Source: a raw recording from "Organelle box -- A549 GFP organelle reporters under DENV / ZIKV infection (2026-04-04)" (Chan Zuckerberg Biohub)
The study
Live human lung adenocarcinoma A549 cells, each well carrying one GFP-tagged organelle marker (seven markers in all), were imaged in 3D every 6 h on a spinning-disk confocal, either uninfected or infected with Dengue or Zika virus. The collection lets organelles be compared across these conditions.

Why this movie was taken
It is one field of an uninfected control well (B4), one of 18 uninfected fields (wells B1 and B4) filmed with this marker; Dengue and Zika have 18 fields each. No virus is stated for this well. Left panel: GFP-tagged GOLGA2, a Golgi apparatus marker, as the archive's maximum projection, which may not span the whole cell depth; gamma 0.7, fixed contrast, brightest parts can saturate. Right panel: label-free phase of the same field, one plane, reconstructed from brightfield. Scale 0.352 µm per pixel. Five frames at 0, 6, 12, 18 and 24 h after the first; filming began a few hours after virus was added to the infected wells. Cells can move, divide or detach unseen between frames. No bleaching, drift or focus correction was added. Virtual-stain nucleus and membrane channels are not shown. Fields of one well may overlap and are not independent replicates.

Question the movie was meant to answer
In uninfected cells, what do the GOLGA2 signal, cell shape and cell number look like over 24 h, and does anything change, as a baseline for the infected wells?

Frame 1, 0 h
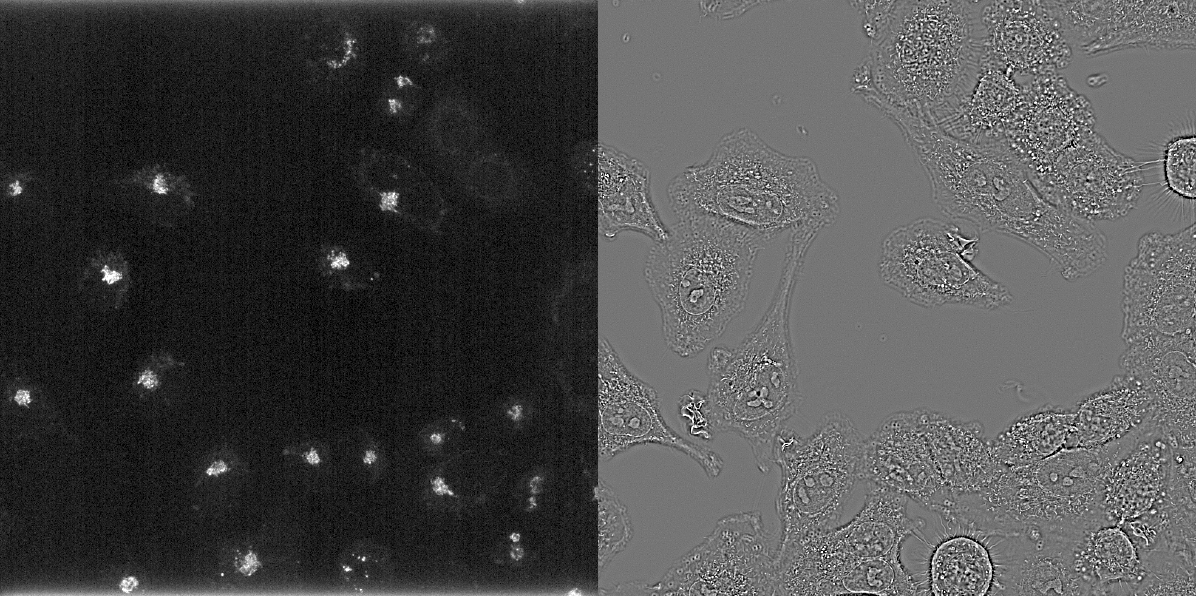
These A549 lung epithelial cells are spread and growing below confluence, in islands with about a third of the substrate still bare, and most hold their Golgi as one compact body beside the nucleus. GOLGA2 (GM130) is a matrix protein of the cis-Golgi face. From other work, it helps tether vesicles arriving from the ER and helps organise Golgi stacks, while dynein draws the stacks along microtubules toward the centrosome (PMC8834581), where they join into a ribbon. Dengue and Zika viruses replicate on ER membranes and mature through the Golgi, so infection could alter this marker. This well shows what 24 h of ordinary growth and division does to it.

At the start, the close-up resolves dense, knotted clusters with a fainter halo, probably peripheral Golgi elements or marker in the cytoplasm and ER. Organisation varies: one cell in the upper island has its Golgi strung out in a broken arc, and two neighbours there show only dim haze, perhaps from weak expression. A lower cell carries two nuclei, apparently in one cytoplasm, and beside them a single Golgi several times larger than usual; an earlier failed cytokinesis is the likely origin, cell fusion the alternative. Two cells about 22 µm across have rounded up but remain anchored by radiating retraction fibres, probably in mitosis. In both, GOLGA2 lies in scattered puncta, fitting the Golgi disassembly known to occur at mitotic entry. The population therefore appears healthy and cycling.

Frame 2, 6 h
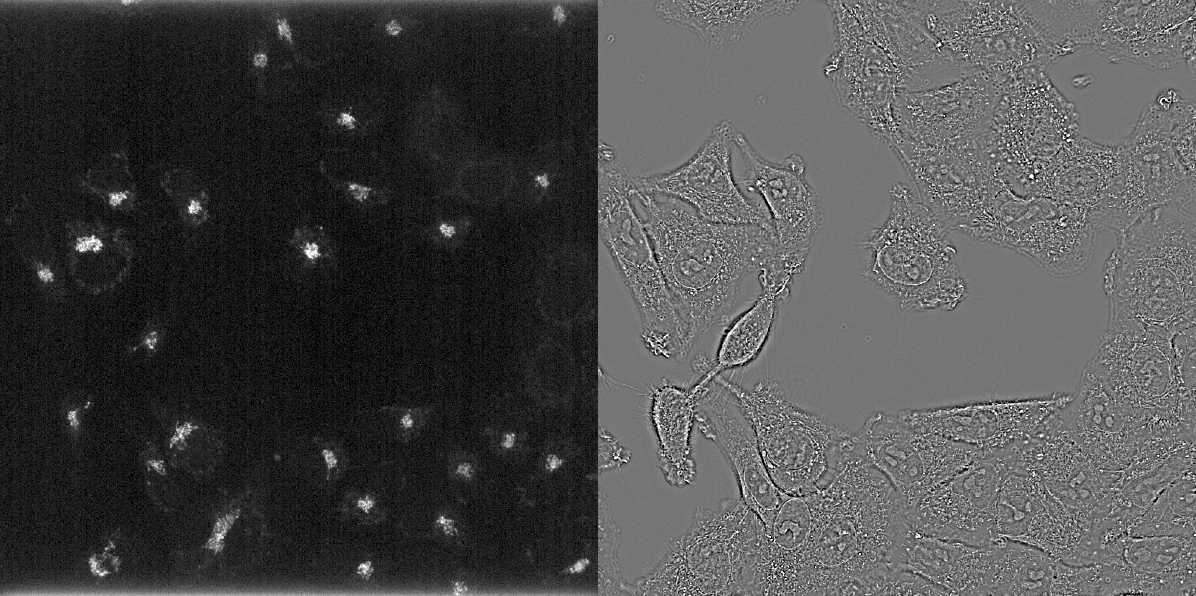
The culture keeps proliferating and moving, and the Golgi stays mostly compact as it does so. Neither rounded cell remains: flattened neighbours with single dense GOLGA2 bodies occupy both places. This fits mitotic exit, when Golgi fragments are known to fuse and gather again at the centrosome, but the 6 h gap hides the divisions themselves.

At the left, where one elongated cell lay, two narrow, thick cells are joined by a thin strand, each with its own Golgi. They are probably daughters still linked by a cytokinetic bridge; two migrating cells that met is the alternative. The upper-left island now holds more cells, through division, immigration or both.

Golgi shape ranges from tight knots to loosened ribbons and a partial ring, so moderate spreading of this marker occurs without infection. The longest ribbon lies between the two nuclei of what is probably the binucleate cell seen at 0 h: one nucleus again has an arched nucleolus and the other scattered ones, and no boundary is visible between them. A single shared Golgi would fit stacks gathering at clustered centrosomes. The dim haze persists among upper-island cells, favouring weak expression over a passing mitotic state.

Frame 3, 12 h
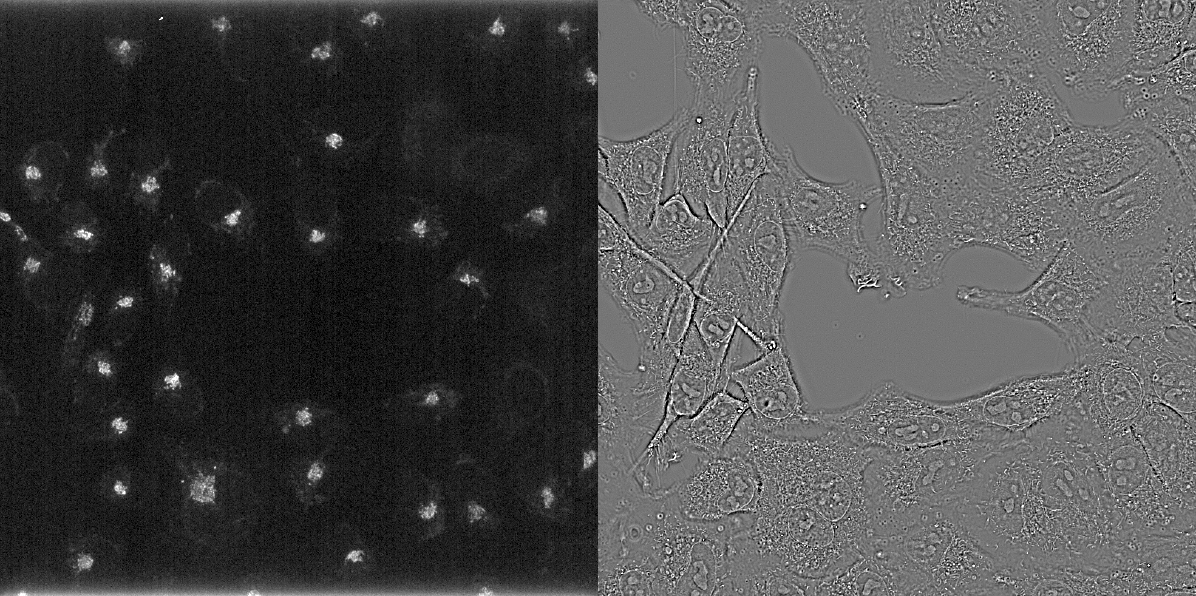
The A549 cells are closing the bare space by spreading, migrating and probably dividing, leaving about an eighth of the field open, and the Golgi stays mostly compact as they crowd. The left and upper islands have joined the neighbouring sheet, and the cell that stood alone at 6 h can no longer be singled out. More GOLGA2 bodies now lie at the left, but with no clearly rounded cell in view, hidden divisions and immigration cannot be separated. The two bridge-linked cells cannot be traced through this crowd, so their being sisters remains unproven.

Narrow cells there stretch long processes across one another. In two of them the Golgi is drawn out along the cell's axis, probably because the narrow cell body constrains where the stacks can lie. In the lower sheet, the broad cell plainly contains two touching nuclei, served by one large, loosened Golgi with nearby puncta. It is probably the binucleate cell of the earlier frames, and its Golgi holds about three times the typical GOLGA2 signal, so a larger cell with doubled nuclear content explains the size better than ribbon remodelling before mitosis. The same upper-sheet region still shows only dim haze, further favouring stably weak expression.

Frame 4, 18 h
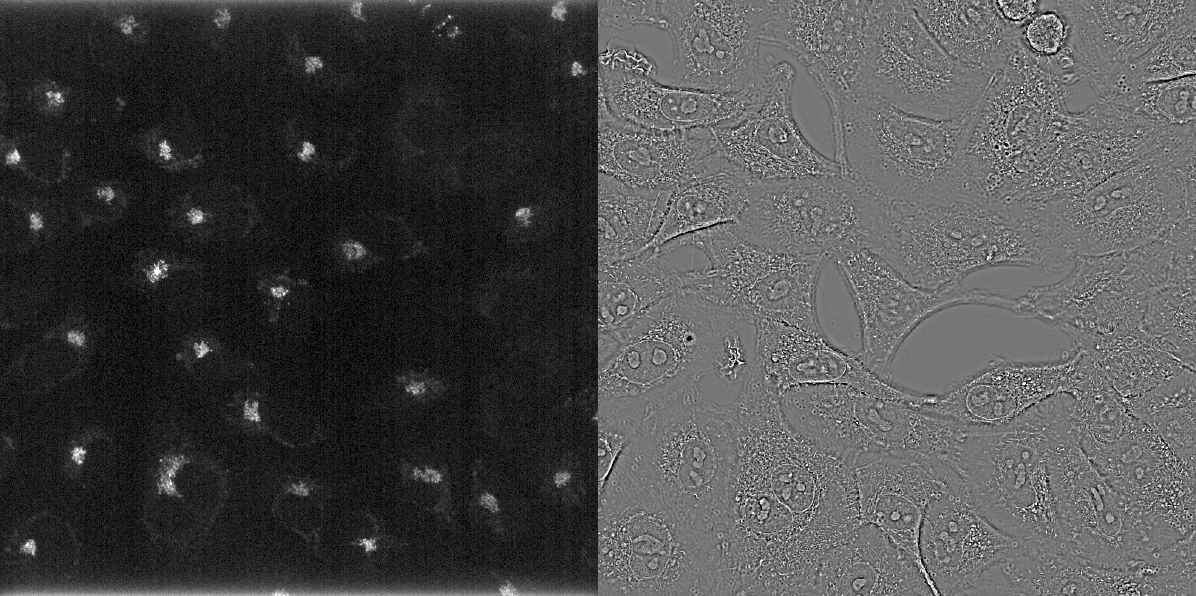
The A549 cells have nearly sealed the sheet, leaving several openings, the largest about 60 µm long, with smooth concave edges, a shape that often reflects contractile actin cables under tension. At the left, the crossed narrow cells have flattened and spread apart. No drawn-out Golgi remains among them and their GOLGA2 bodies are compact, consistent with the earlier shape being imposed by a narrow cell body, though individual cells cannot be matched.

A touching pair of small rounded cells lies at the upper right. The one fully in view is about 14 µm across, against about 22 µm for the rounded cells at 0 h, so the two are probably sisters late in division rather than two cells entering mitosis. GOLGA2 there lies in bright puncta partly gathered into a cluster, fitting mitotic fragments beginning to regroup; rounding with Golgi fragments could also come from dying cells. Division therefore probably continues as the sheet closes.

The broad lower cell is still flat and still binucleate, and its large Golgi sits in the notch between the two touching nuclei. One shared Golgi in this place fits stacks gathered at centrosomes lying together between the nuclei, though no marker shows the centrosomes. The dim-haze region persists.

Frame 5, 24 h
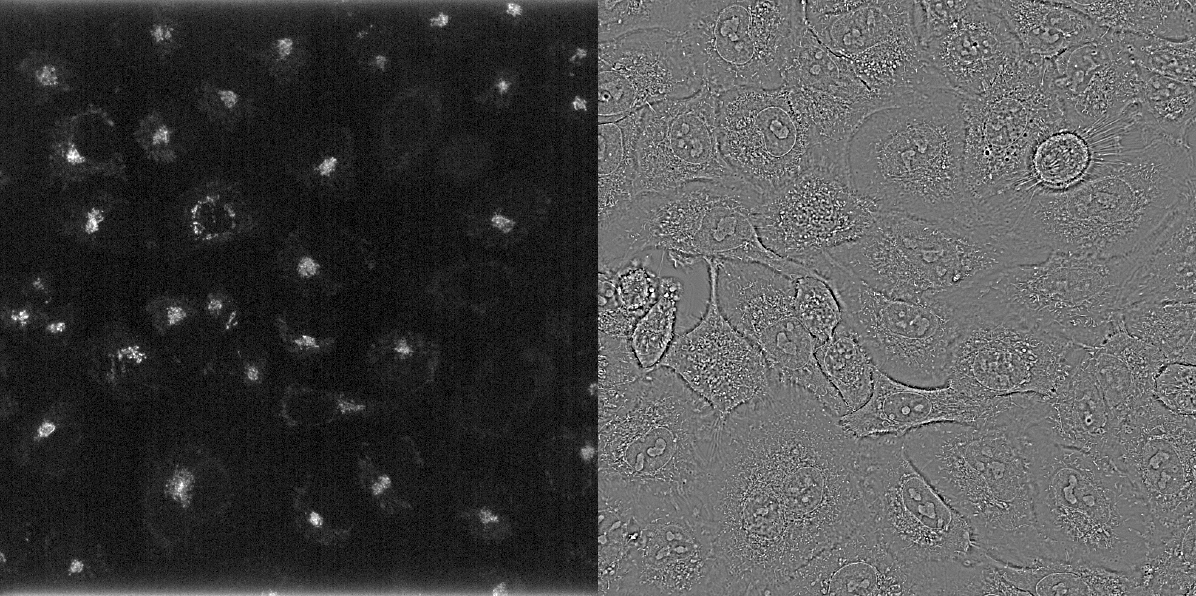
The A549 sheet has sealed the openings present at 18 h, leaving only a small gap at the left, while proliferation apparently continues. The rounded pair at the upper right has given way to flat cells with mostly compact GOLGA2 bodies, favouring completed division over death. Another cell farther down has rounded up on retraction fibres, but it lies in the weakly expressing region, so its Golgi state cannot be read.

Left of centre, two small, thick neighbours are probably recent daughters. Each has a compact Golgi, and the upper one holds a short separate piece near their contact; in other cells, each daughter re-forms one Golgi element near the midbody and another near the centrosome (PMC5879097). Beside the remaining gap, small thick cells with blistered surfaces keep mostly compact Golgi; they may be recently divided or stressed. Farther up, a granular, still-spread cell has GOLGA2 puncta in a ring, probably around a nucleus whose outline is hidden by granules, and a second granular cell near the gap has a Golgi loosened into a clump with trailing strands. Both could be ribbon breakup before mitosis, though stress or ordinary variation could also do this.

The broad lower cell remains flat and binucleate with its single large Golgi, so it has not divided in view. As a baseline, then, most Golgi stay compact, but scattered, ringed and enlarged forms arise without added virus.

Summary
A549 cells keep the Golgi together through GOLGA2-bearing cis-Golgi membranes that, from other work, dynein gathers near the centrosome. The ribbon is taken apart at mitosis and rebuilt in the daughters. At 0 h, islands of spread cells had mostly compact juxtanuclear Golgi, while two rounded cells, both with scattered GOLGA2 puncta, were probably in mitosis. By 6 h flat cells with compact Golgi occupied their places. At 12 h the islands had merged and narrow cells crossed one another, two with drawn-out Golgi. By 18 h the sheet was nearly closed, and a touching pair of small rounded cells with GOLGA2 puncta was probably finishing division. At 24 h that pair had given way to flat cells, another cell had rounded up, and two probable daughters each held a compact Golgi, one with a separate piece nearby. One small gap remained. A probable single binucleate cell kept one unusually large Golgi throughout. Spreading, migration and probable division together closed the sheet; no complete division was followed.

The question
The movie answers this partly. All five frames show that GOLGA2 is mostly a compact body beside the nucleus, with no lasting population-wide dispersal. The bodies' median peak brightness falls by about a fifth here, but not in another field of the same well, so it is not a general trend. Cell shape changes clearly, from islands (0–6 h) through crowded narrow cells (12 h) to a nearly continuous sheet (18–24 h): bare substrate shrinks from about 33% to 25%, 12%, 3% and almost none, and two other uninfected fields close similarly. Cell number probably rises: a count of discrete GOLGA2 bodies goes from about 25 at 0 h to 31, 38, 33 and 41, upward but not steadily. That is only a rough proxy, because weakly expressing cells are missed, fragments confuse counting and cells cross the field edges. Scattered (0, 18 h) and ringed (24 h) Golgi arise without added virus. One field cannot give their frequency, and infected wells must be compared at matched density.

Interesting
1. At 24 h a granular, still-spread cell carries a ring of GOLGA2 puncta, probably around its nucleus. This could be ribbon unlinking in late G2, which in other cells precedes mitotic entry (PMC10941482), or stress. The ring is clear but its cause uncertain; imaging every few minutes with a cell-cycle reporter and a death dye would separate these.

2. Neighbouring cells in the upper right show only haze from 0 h onward, and a cell rounds up there at 24 h. They may be relatives that inherited weak marker expression. Weak signal is clear, shared ancestry a guess. Lineage tracking plus antibody staining for total GOLGA2 would test it, and show whether their Golgi is normal.

3. The broad lower cell has two nuclei and one Golgi carrying roughly three to four times the typical GOLGA2 signal. The two nuclei and large Golgi are clear, and matching nucleoli make its identity from 0 to 6 h likely. It was already binucleate at 0 h, so how it arose (failed cytokinesis or fusion) was not seen. Golgi size may scale with nuclear content or cell size, with stacks pooled at clustered centrosomes. Measuring Golgi volume, cell volume, DNA content and centrosome position in mono- and binucleate cells would test it.

